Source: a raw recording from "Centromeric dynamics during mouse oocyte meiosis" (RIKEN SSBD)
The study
The collection holds confocal time-lapses of mouse oocytes in meiosis, on SUMO, PIAS ligases, Sgo2 and PP2A at centromeres, and on centromeric cohesion.

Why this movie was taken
It is one of several recordings of oocytes expressing mNeonGreen-PIAS1-CENP-C; others in the set express mNeonGreen-CENP-C without PIAS1, presumably for comparison. Joining PIAS1, a SUMO ligase, to the centromere protein CENP-C was presumably meant to bring it to centromeres; the record does not state the aim. Green is the fusion; magenta is H2B-mCherry (chromosomes). Single fluorescence panel, no transmitted light. Each frame is a maximum projection of 10 planes 2.7 µm apart, so depth is lost. 0.068 µm per pixel, field 30 µm; 45 frames about 20.1 min apart, 0 to 882.5 min. Time zero is the start of the file; the meiotic stage then is not recorded, and no treatment time is given. 17 frames are missing and black, so there are gaps. Whole-field jumps are probably re-centring on the chromosomes. Images are smoothed, gamma 0.8, with fixed contrast per channel for this movie alone, so brightness cannot be compared between movies; bleaching is uncorrected.
Question the movie was meant to answer (inferred): in an oocyte expressing PIAS1 fused to CENP-C, where is the fusion over time, and how do the chromosomes behave during meiosis?

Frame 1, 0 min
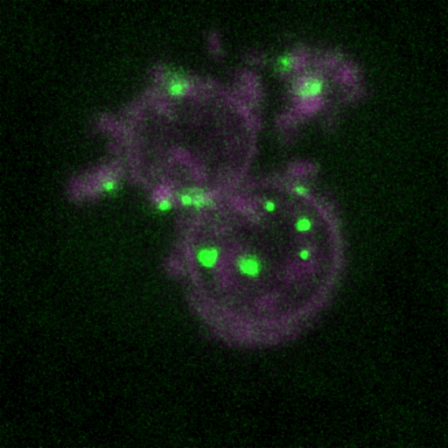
A mouse oocyte enters meiosis I with 20 bivalents, each a pair of homologues joined by crossovers and by cohesin along the arms. Centromeric cohesin must outlast the first division, protected by Sgo2-PP2A, so that sister chromatids stay together until meiosis II. CENP-C sits on centromeric chromatin and supports the kinetochore. PIAS1 promotes the attachment of SUMO to other proteins, so fusing the two presumably tests what extra SUMO ligase at centromeres does to chromosome behaviour.

The oocyte appears still to be in prophase I, with an intact nucleus (germinal vesicle) inferred rather than seen. H2B-mCherry shows faint, decondensed chromatin instead of compact bivalents. Much of it wraps two round, chromatin-poor bodies about 9-10 µm across, most likely nucleoli, and other clumps lie apart.

The fusion is concentrated in about a dozen foci of very unequal size, far fewer than 40 homologous centromeres. Centromeres of prophase oocytes often gather in chromocentres, so the larger foci are probably clusters; the fainter haloes around some may be fusion on neighbouring heterochromatin. Several of the brightest foci overlie the lower nucleolus with little H2B signal of their own. They could be centromeres on its surface, flattened by projection, or non-centromeric assemblies of overexpressed fusion.

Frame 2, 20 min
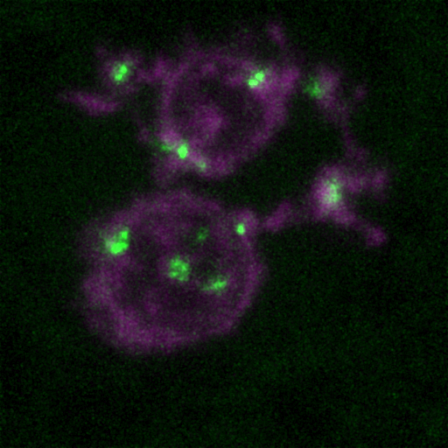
The oocyte still looks to be in prophase I: two nucleoli persist, each wrapped in H2B-positive chromatin, and no compact bivalents have formed. The nucleoli have moved apart and the chromatin around them has rearranged, so nuclear contents are mobile on this timescale, although nuclear rotation may account for part of the shift.

Several fusion foci are no longer smooth spots but clusters of smaller granules or pairs. This favours groups of centromeres loosening or turning into view, and weakens the idea of solid aggregates. Beside the nucleoli, H2B-labelled strands radiate from a fusion-rich centre, as expected if telocentric mouse chromosomes share a chromocentre and extend their arms outward.

Over the lower nucleolus, the foci are fewer and mostly dimmer. The fusion may be dispersing there, but widely spaced planes can also miss small foci. The slightly sharper chromatin might mark early condensation, though one interval cannot establish this.

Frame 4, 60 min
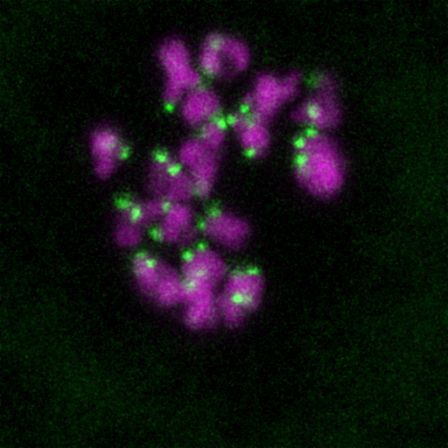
The oocyte has resumed meiosis: by 60 min its chromatin has condensed into compact bivalents and both nucleoli are gone. Nuclear envelope breakdown has very probably occurred, driven by rising CDK1 activity, which in oocytes also promotes condensation and nucleolar disassembly. The missing 40 min frame hides the order of these events. H2B-mCherry looks brighter mainly because the same chromatin is packed more tightly.

The fusion has resolved from a few clusters into roughly 30 small foci, mostly at chromosome ends or edges, as expected for telocentric mouse centromeres. With some overlapping or missed, this approaches the 40 expected. No large chromosome-free assembly remains, so the earlier foci over the nucleolus were more likely clustered centromeres than aggregates.

Several chromosome bodies carry two foci on the same side, about 1-1.5 µm apart. If these are homologous centromeres, those bivalents are not yet stretched between opposite poles. The chromosomes form a loose, irregular group with no metaphase plate, consistent with early prometaphase I; the spindle is unlabelled.

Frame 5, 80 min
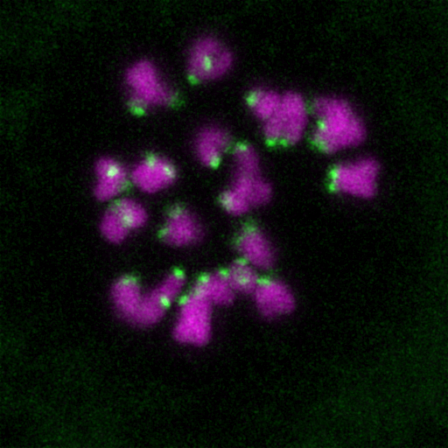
The oocyte continues through early prometaphase I, with its bivalents separating from one another and spreading into a loose shell or ring. The crowded central chain seen at 60 min has opened up, and about 15 compact bodies are now distinguishable, some probably containing two overlapping bivalents. The group has widened only modestly.

The bivalents have also become more clearly oriented: around much of the group, centromeric fusion foci face the interior while arms point outward. In other mouse oocytes, microtubules assembling into a ball push arms outward while kinetochores remain closer to its surface, leading to a belt around the forming spindle. That probably explains this arrangement, but microtubules are unlabelled, several bivalents still project inside the group, and depth is lost.

Many bivalents keep paired foci on the same side, so most homologous centromeres still do not appear to be stretched towards opposite poles. PIAS1-CENP-C remains centromere-associated, with no clear spread along the arms.

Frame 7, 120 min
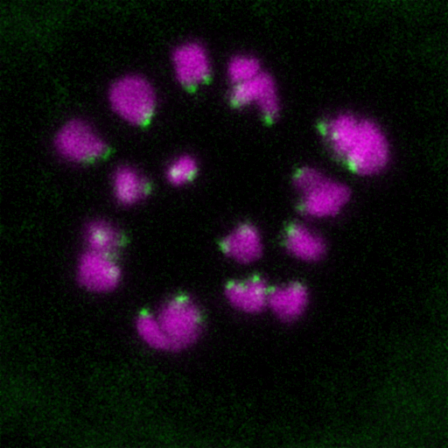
The bivalents have continued their prometaphase I rearrangement and now form a clear ring around a chromosome-free centre. The bodies that crossed the middle at 80 min have moved outward or merged into the ring's inner edge, while the group has grown only slightly, to about 22 µm across. The bivalents have therefore mostly been cleared from the interior. The missing 100 min frame hides their paths.

Nearly every bivalent now points its PIAS1-CENP-C foci inward and its arms outward. This strengthens the earlier belt interpretation: a microtubule mass probably fills the centre, with arms pushed out while kinetochores engage its surface. The spindle remains unlabelled, and projection could flatten a shell into a ring.

Many bivalents still carry two foci on the same inner side, often 1-2 µm apart, so stable stretching of homologous centromeres toward opposite poles is not evident. The fusion's centromeric localisation has not prevented this ordered arrangement. Its foci look somewhat dimmer, but bleaching or depth could explain that.

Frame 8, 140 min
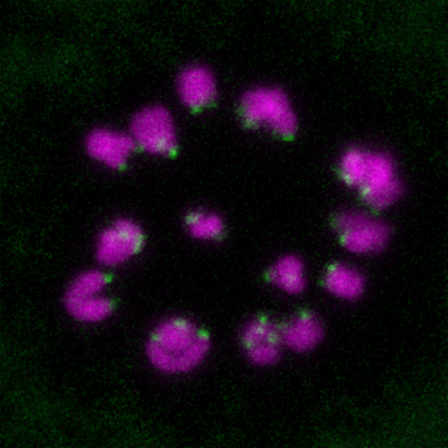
The oocyte remains in prometaphase I, with its bivalents held in the same belt. Their order is largely preserved and the ring is still about 22 µm across, so the rapid outward spreading has slowed and the remaining changes are mainly within individual bivalents and at their centromeres.

Most PIAS1-CENP-C foci still face inward, but they are fading steadily: the brightest have lost about a fifth of their contrast since 120 min and nearly half since 60 min, while the surrounding cytoplasmic signal is unchanged. The fusion may be leaving centromeres, although bleaching of a slowly exchanging pool could look similar. One bivalent on the ring's flank has opened into a clear C, with foci at its two inward tips less than 2 µm apart. This fits homologues joined through their arms by crossovers while both centromeres engage the central microtubule mass, though the spindle is unseen.

A small bivalent now lies further in than its neighbours, so outward clearing was not complete. It is probably the one on the inner edge at 120 min, but two small bodies lay there then and only one is separately visible now. Its foci lie at roughly opposite ends, about 2 µm apart. It could be starting to stretch between poles, but simple rotation would look the same. Elsewhere same-side foci persist, without general biorientation.

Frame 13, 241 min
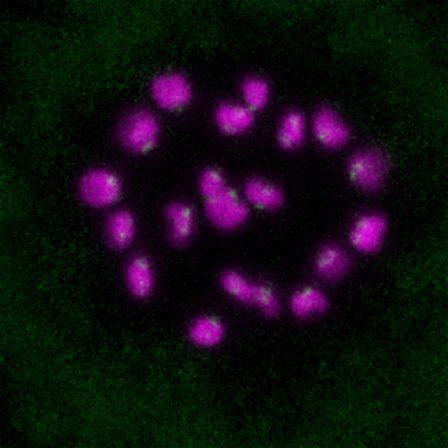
The oocyte is still in meiosis I without a compact plate, but its bivalents have redistributed. The ring has contracted slightly, to about 21 by 19 µm, and four bodies now lie in its formerly clear interior. They probably moved in as the microtubule mass reorganised, though some could lie above or below the belt. The 100 min gap hides their paths.

Counting lobed bodies as pairs, about 20 are visible, consistent with 20 individual bivalents and no widespread homologue separation. Most look smaller and smoother, suggesting further condensation or a change of view.

Many PIAS1-CENP-C foci now overlie the chromatin instead of its inner edge, and some oval bivalents have signal near both ends. These may be starting to biorient, but stretching along the viewing axis would be hidden. The foci are clearly dimmer while the surrounding cytoplasmic signal is not, so bleaching alone is a weaker explanation; some fusion may have left centromeres, although depth or continued synthesis could contribute.

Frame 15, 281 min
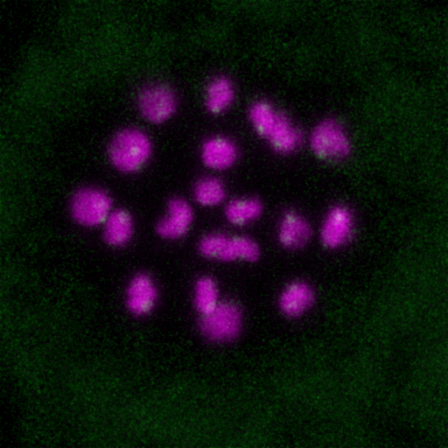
The oocyte is still in meiosis I, and its bivalents are gathering further inward, turning the hollow belt into a more evenly filled disc. About seven bodies now occupy the interior, and the group has tightened to roughly 19 by 18 µm. Counting lobed bodies as pairs again gives about 20, so there is still no sign of homologue separation.

Kinetochore-microtubule forces are probably drawing bivalents into a growing spindle. A filled disc of mostly rounded, well-spaced bodies could also be a forming metaphase I plate seen along the spindle axis. The 241 min description of no compact plate was therefore too firm: a plate viewed face-on would look spread out, and this projection cannot exclude it.

PIAS1-CENP-C foci remain weak, and many overlie chromatin. One interior bivalent carries foci on opposite edges, whereas its neighbour keeps two on the same side. Stretching along the viewing axis would be hidden, so biorientation remains unresolved.

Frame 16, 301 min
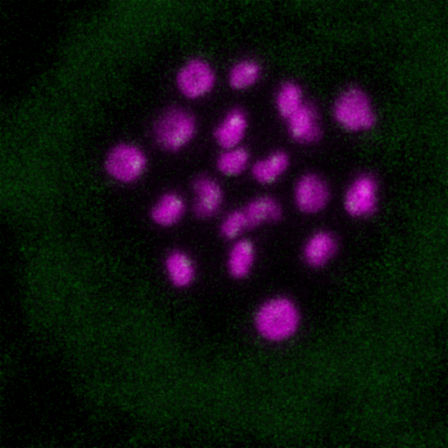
The oocyte remains in meiosis I, and its bivalents are still moving individually inside the central group. Two touching pairs have come apart into single bodies, which supports the earlier counting of lobed bodies as pairs. Exactly 20 bodies can now be matched between frames, as expected if homologues are still joined.

Relative to the group, several flank bivalents moved inward by roughly 1-1.5 µm, while one large, rounded bivalent moved outward and now sits apart, about 4.6 µm from its former neighbour instead of 2 µm. One outlier is not anaphase. It more likely reflects changing or unstable kinetochore attachment, although a bivalent sliding around a curved spindle surface could look similar in projection. The collective shift of about 3 µm could be spindle drift or stage movement.

PIAS1-CENP-C foci remain faint. One interior bivalent keeps foci on opposite edges, but others show one or none clearly, so biorientation is still unresolved. This continued rearrangement argues against a settled metaphase plate.

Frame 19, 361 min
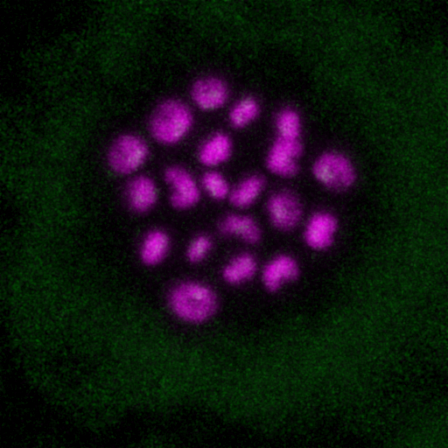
The oocyte remains in meiosis I, and its bivalents are now moving more as one set. The group has tightened to about 17 µm across, and the outer bivalents have mostly shifted the same way around the centre, by about 15-25°, while keeping their neighbours. Such shared movement would fit chromosomes held by one spindle that is turning, although rotation of the whole oocyte would look similar. The large outlier has moved back toward the group centre, from about 9.6 to 7.7 µm, so its displacement was temporary.

Twenty bodies are again countable, and another touching pair has separated, so homologues still appear joined. That is unsurprising less than 6 h after meiotic resumption; mouse oocytes commonly take longer to reach anaphase I.

The coordinated, compact disc weakens my 301 min argument against a metaphase plate: a plate viewed face-on is now plausible. PIAS1-CENP-C has dimmed to about a fifth of its 60 min focus contrast, yet nearly every bivalent keeps one or a few faint foci. These mostly lie over the middle of the chromatin instead of at opposite ends. That is how bivalents stretched along the viewing axis would look, but same-side centromeres facing the viewer would look similar, so biorientation remains unresolved.

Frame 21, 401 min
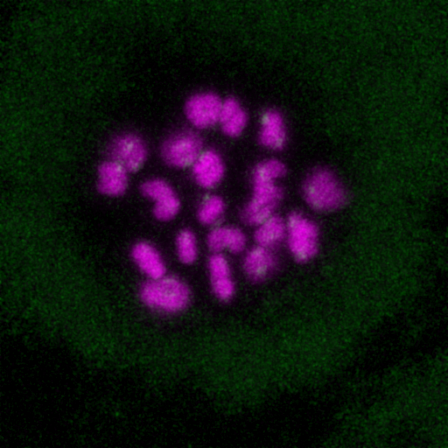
The oocyte is still in meiosis I, and several bivalents now look stretched, which could be the first good hint of biorientation. At least three carry faint PIAS1-CENP-C foci at or near opposite ends, about 1.7-2.4 µm apart, as expected if kinetochores pull homologous centromeres apart while crossovers and arm cohesin hold them together. Several rod-like bivalents also lie roughly parallel, tilted differently from most at 361 min, so a turning spindle could be bringing its axis partly into view. Rotation of the oocyte would look similar.

Alignment is incomplete: a C-shaped bivalent and a bilobed neighbour point elsewhere, and many foci are unresolved. Bivalents remain scattered over about 17 by 15 µm, with more touching or overlapping. If the parallel rods mark the spindle axis, the plate seen face-on that I favoured at 361 min becomes less likely, and congression is unfinished.

About 20 bodies remain, allowing for an unresolved column, and no two sets separate, so anaphase I has not begun.

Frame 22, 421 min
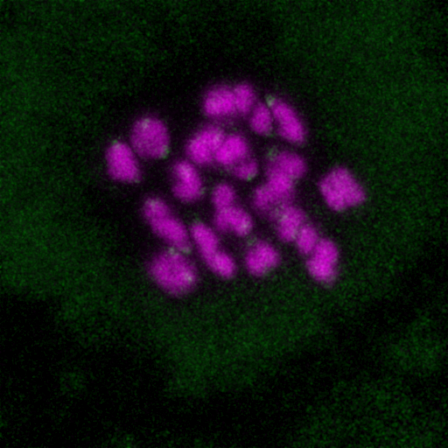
The evidence for biorientation has strengthened: many bivalents now stretch along roughly one shared axis. Both bivalents on the flank opposite the outlier carry PIAS1-CENP-C foci at opposite ends, about 2.3 and 2.9 µm apart, and several elongated bivalents elsewhere tilt the same way. Some foci sit just beyond the H2B-labelled chromatin, as expected if kinetochores lead and arm cohesion resists. The shared tilt probably marks a spindle axis lying largely in view, so the face-on plate considered earlier is now unlikely.

Orientation has outpaced congression. Bivalents remain scattered along this axis as well as across it, over about 17 by 14 µm, and the outlier is still apart.

I count roughly 20-22 bodies. Two small ones, each with one clear focus, lie where no separate body was obvious before. They could be previously hidden bivalents, parts of overlapping ones, or homologues separated early; projection cannot decide. No two sets move apart, so there is no sign of anaphase I.

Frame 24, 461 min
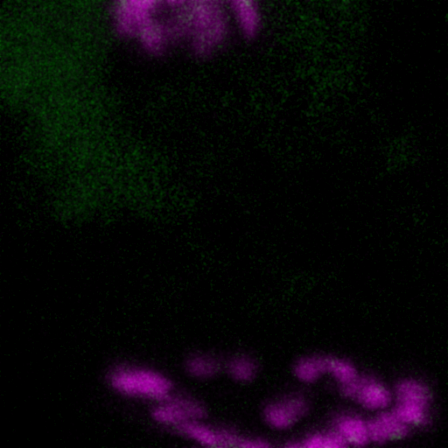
The oocyte has very probably entered anaphase I, though the event itself falls in the 40 min gap. The chromosomes now form two groups with about 20 µm between them and no H2B-labelled laggard in that space, as far as the imaged depth shows. This fits APC/C-driven securin and cyclin B loss freeing separase to cleave arm cohesin, after which the spindle pulls and pushes homologues apart.

Bivalents were still scattered at 421 min, so either they aligned quickly or segregation began before congression was complete; the latter could reflect a permissive spindle checkpoint, but no plate or anaphase onset was recorded.

Both groups are cut off, so equal segregation cannot be checked. The more visible one is an open, curved band about 21 µm across, surprisingly broad for an anaphase set. Two dim neighbouring bodies on its inner side could be deeper dyads or separated sister chromatids. PIAS1-CENP-C foci are barely detectable, leaving centromeric cohesion unresolved.

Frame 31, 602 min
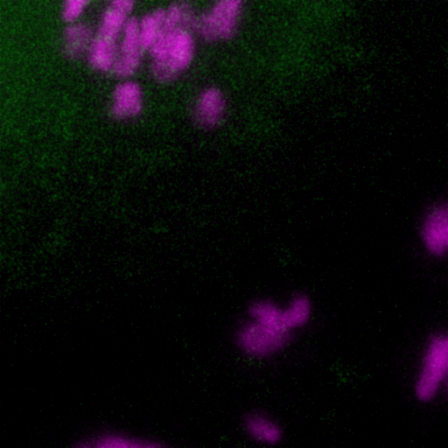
The oocyte has completed the main separation of anaphase I and is moving into meiosis II without rebuilding nuclei, but its retained chromosomes first scattered. By 501 min that set had packed into a cluster about 10 µm wide, in a zone poor in fusion that may mark spindle, bordered by fusion-containing cytoplasm. By 521 min it had loosened, with a clump about the size of several chromosomes at its edge, and by 542 min it had broken into separate bodies and small clusters over at least 14 µm. By 602 min most lie together again as distinct rods in a group about 12 µm wide, with two bodies apart. This spreading and regathering suits a spindle being rebuilt for prometaphase II.

The other set lies beyond the cytoplasmic border, where fusion signal is nearly absent, probably in the first polar body, and has scattered widely. Polar body chromosomes often disperse, though the cell boundary is unlabelled.

Segregation looks less clean than my 461 min note implied. At 501 min dim H2B-positive bodies lay between the sets, and at 542 min a clump sat near the edge of the fusion-containing cytoplasm, about 4-5 µm from the retained set on the side facing the other set; its later fate falls in missing frames. These may be laggards or prematurely separated chromatids, but the dim bodies could be out-of-focus chromosomes, and both sets remain cut off. PIAS1-CENP-C foci are too faint to tell sister pairs from single chromatids, so centromeric cohesion remains unresolved.

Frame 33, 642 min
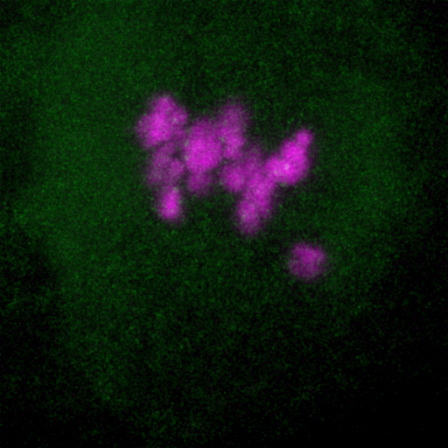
The oocyte keeps its chromosomes condensed into meiosis II but has not gathered them into a recognisable metaphase II plate, about 3 h after anaphase I. With the retained set now apparently whole in view, it forms a patchy group about 12 by 9.5 µm, with gaps inside and one body roughly 5 µm from its nearest neighbour. This fits continuing prometaphase II, with kinetochore-microtubule attachments still being corrected, although a tilted plate could look broad in projection.

Congression is dynamic: of the two bodies lying apart at 602 min, one had apparently rejoined the group by 622 min. The present outlier may be either of these or a third chromosome, because the field jumped in between.

I can separate about 12-14 lobes, so overlap prevents checking for 20 dyads. Faint PIAS1-CENP-C points persist on some chromosomes, suggesting residual centromeric fusion, but they do not resolve sister pairing. The probable polar body set is now outside the field.

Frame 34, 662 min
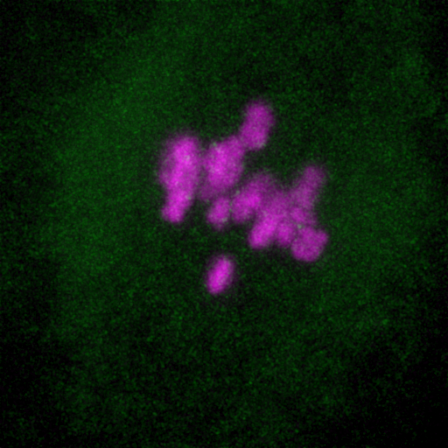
The oocyte remains in prometaphase II, with chromosomes still changing places but perhaps beginning to adopt a shared orientation. The round, dim outlier of 642 min has probably rejoined the group, because a body much like it now touches the flank. Another, brighter rod lies about 4 µm from its nearest neighbours. Shape and brightness suggest two chromosomes exchanging roles, but 20 min is long enough for identities to be confused.

Many chromosomes are now rods tilted roughly the same way, across an uneven band about 11 µm long. If they are aligning with a spindle axis, this could be an early metaphase II plate, with the detached rod and one on the opposite side still off it. Rotation into view could look similar, and the overall spread has not shrunk.

I still separate only about 13 bodies. PIAS1-CENP-C persists as faint points, some at chromosome edges, but no sister pairs can be assigned. No two sets separate, so anaphase II has not begun.

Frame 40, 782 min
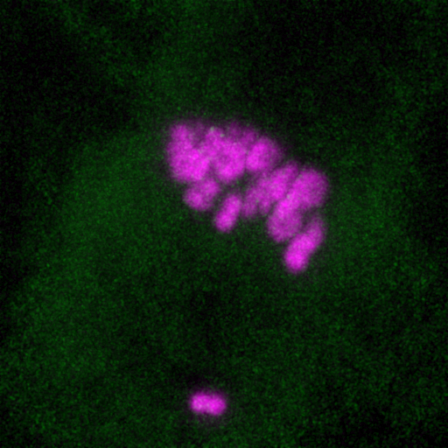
The oocyte now holds most of its chromosomes in something much closer to a metaphase II plate, about 5.5 h after anaphase I, but one chromosome is stranded far from it. H2B-labelled rods lie roughly side by side across a nearly continuous band about 13 by 6 µm, which strengthens the early-plate reading at 662 min. A rod still off the opposite side at 722 min has probably joined the band.

The stray body was about 10 µm from the band at 722 min and remains about 11 µm away. Two bodies lay off that flank at 702 min, within about 3 µm of the group. Either could be the stray, but it would have had to move about 9 µm in 20 min, so it may instead have come from outside the imaged depth. It now lies in fusion-containing cytoplasm, beyond a small fusion-poor area that may belong to the spindle. The probable polar body set lay where fusion signal was nearly absent, so polar body material is less likely, though projection cannot exclude it. A chromosome held near or beyond a spindle pole, without stable attachment to both poles, fits better. Its two lobes could be joined sisters, or two separated chromatids.

Few PIAS1-CENP-C points remain, so sister cohesion cannot be judged. The band has not split, so there is no anaphase II, as expected if the egg is in its normal metaphase II arrest.

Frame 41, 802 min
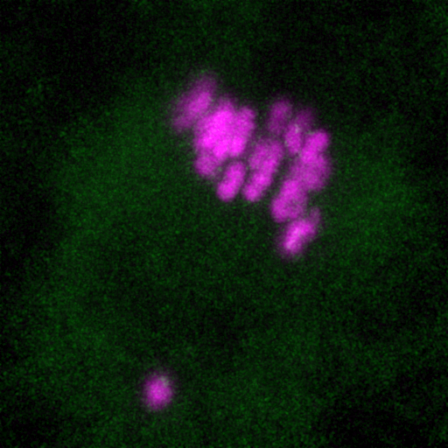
The egg's metaphase II plate is still being adjusted rather than settling: most chromosomes remain parallel rods set across the band, but their packing has loosened. The band is still about 14 µm long but now up to roughly 8 µm wide. A gap has opened beside its densest cluster, two dim bodies stand apart on the side away from the stray, and another dim rod projects from one end. Unbalanced kinetochore pulling could do this, although a tilting plate would also expose chromosomes previously overlapped. My 782 min description of a nearly continuous plate was therefore a passing state.

The stray remains unaligned, now about 12 µm from the nearest rod after shifting mostly sideways relative to the band. Its two lobes appear as one round body with a faint PIAS1-CENP-C focus at its edge, so it probably carries a centromere. It may have turned end-on, or one lobe may have left the imaged depth, so sister separation remains unresolved. The band has not divided into two sets, so there is no anaphase II.

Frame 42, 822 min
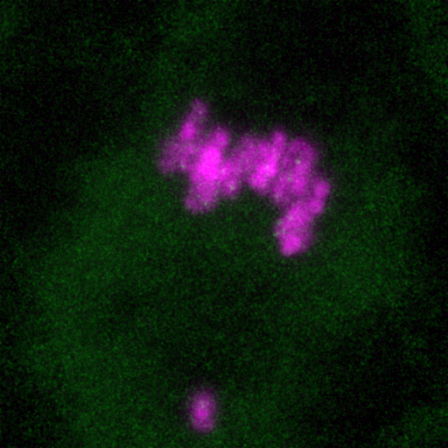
The egg has drawn its metaphase II chromosomes back into one connected group. The gap beside the densest cluster has closed, and the two dim bodies standing apart at 802 min appear to have merged with the band. It is now an arch about 12 µm across, roughly 4 µm thick in the middle but up to 7 µm at one end, where a rod still projects. Kinetochore pulling could be recentring these chromosomes; a tilting plate would also hide gaps, so alignment is improved but not established.

The stray chromosome remains about 12 µm from the nearest rod, having slid roughly 3 µm sideways without approaching. It is oval again, with a faint PIAS1-CENP-C focus inside, which favours turning at 802 min over loss of a lobe. It still shows no sign of congressing.

More faint PIAS1-CENP-C points are visible within the band, so residual fusion persists at some probable centromeres, but sister pairs cannot be assigned. No two sets have separated, consistent with continued arrest.

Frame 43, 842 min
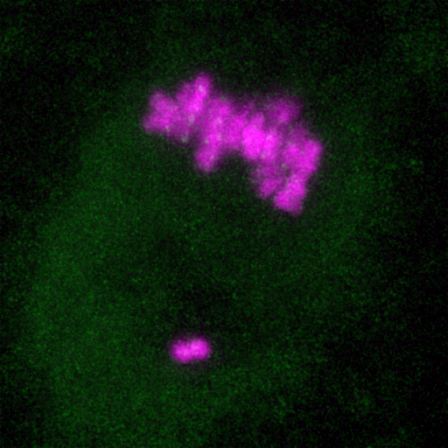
The egg is still reorganising its metaphase II plate: the arch of 822 min has straightened into an oblique band about 13 µm long and mostly 4-6 µm thick, with many rods lying across it. The bent end has come closer into line, as expected if kinetochore forces are pulling chromosomes toward the spindle equator, though a turning spindle could look similar. Alignment is incomplete, because several rods still protrude and a dim body bulges from the side away from the stray.

The stray chromosome has turned by roughly 80°, its two lobes now lying within about 35° of the band's long axis. They moved together, which favours linked sister chromatids over free ones, but two arms of one chromosome remain possible. It is still about 11 µm from the band, so this small change is not convincing congression. A clearer fusion-poor area now separates it from the band, which would fit a spindle with the stray near its far end, though the spindle is unlabelled.

PIAS1-CENP-C persists as faint points along the band without resolvable sister pairs. No two sets have separated, so arrest appears to continue.

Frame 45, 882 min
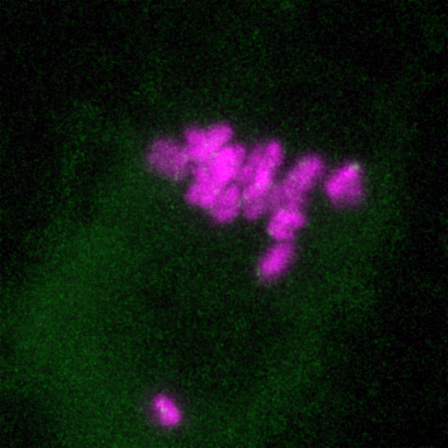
The egg has lost alignment in its metaphase II plate instead of improving it, so the straightening at 842 min was temporary. Several chromosomes remain tightly packed at one end, but the other end has opened: one rod has separated from its neighbours, and two bodies extend in line toward the stray's side. Unstable or unbalanced kinetochore attachment could cause this, although a tilted plate could also expose overlapping chromosomes. The missing 862 min frame hides the paths.

The detached rod and the outermost projecting body carry faint PIAS1-CENP-C signal at their outward-facing tips, as expected if kinetochores are pulled poleward. Without resolved sister pairs, this does not show separated chromatids.

The stray has turned again and remains about 12 µm from the main band, now about 10 µm from the projecting body. Chromosomes have not divided into two sets, so anaphase II has not begun by this final frame. Alignment defects persist, but this oocyte alone cannot tie them to the fusion.

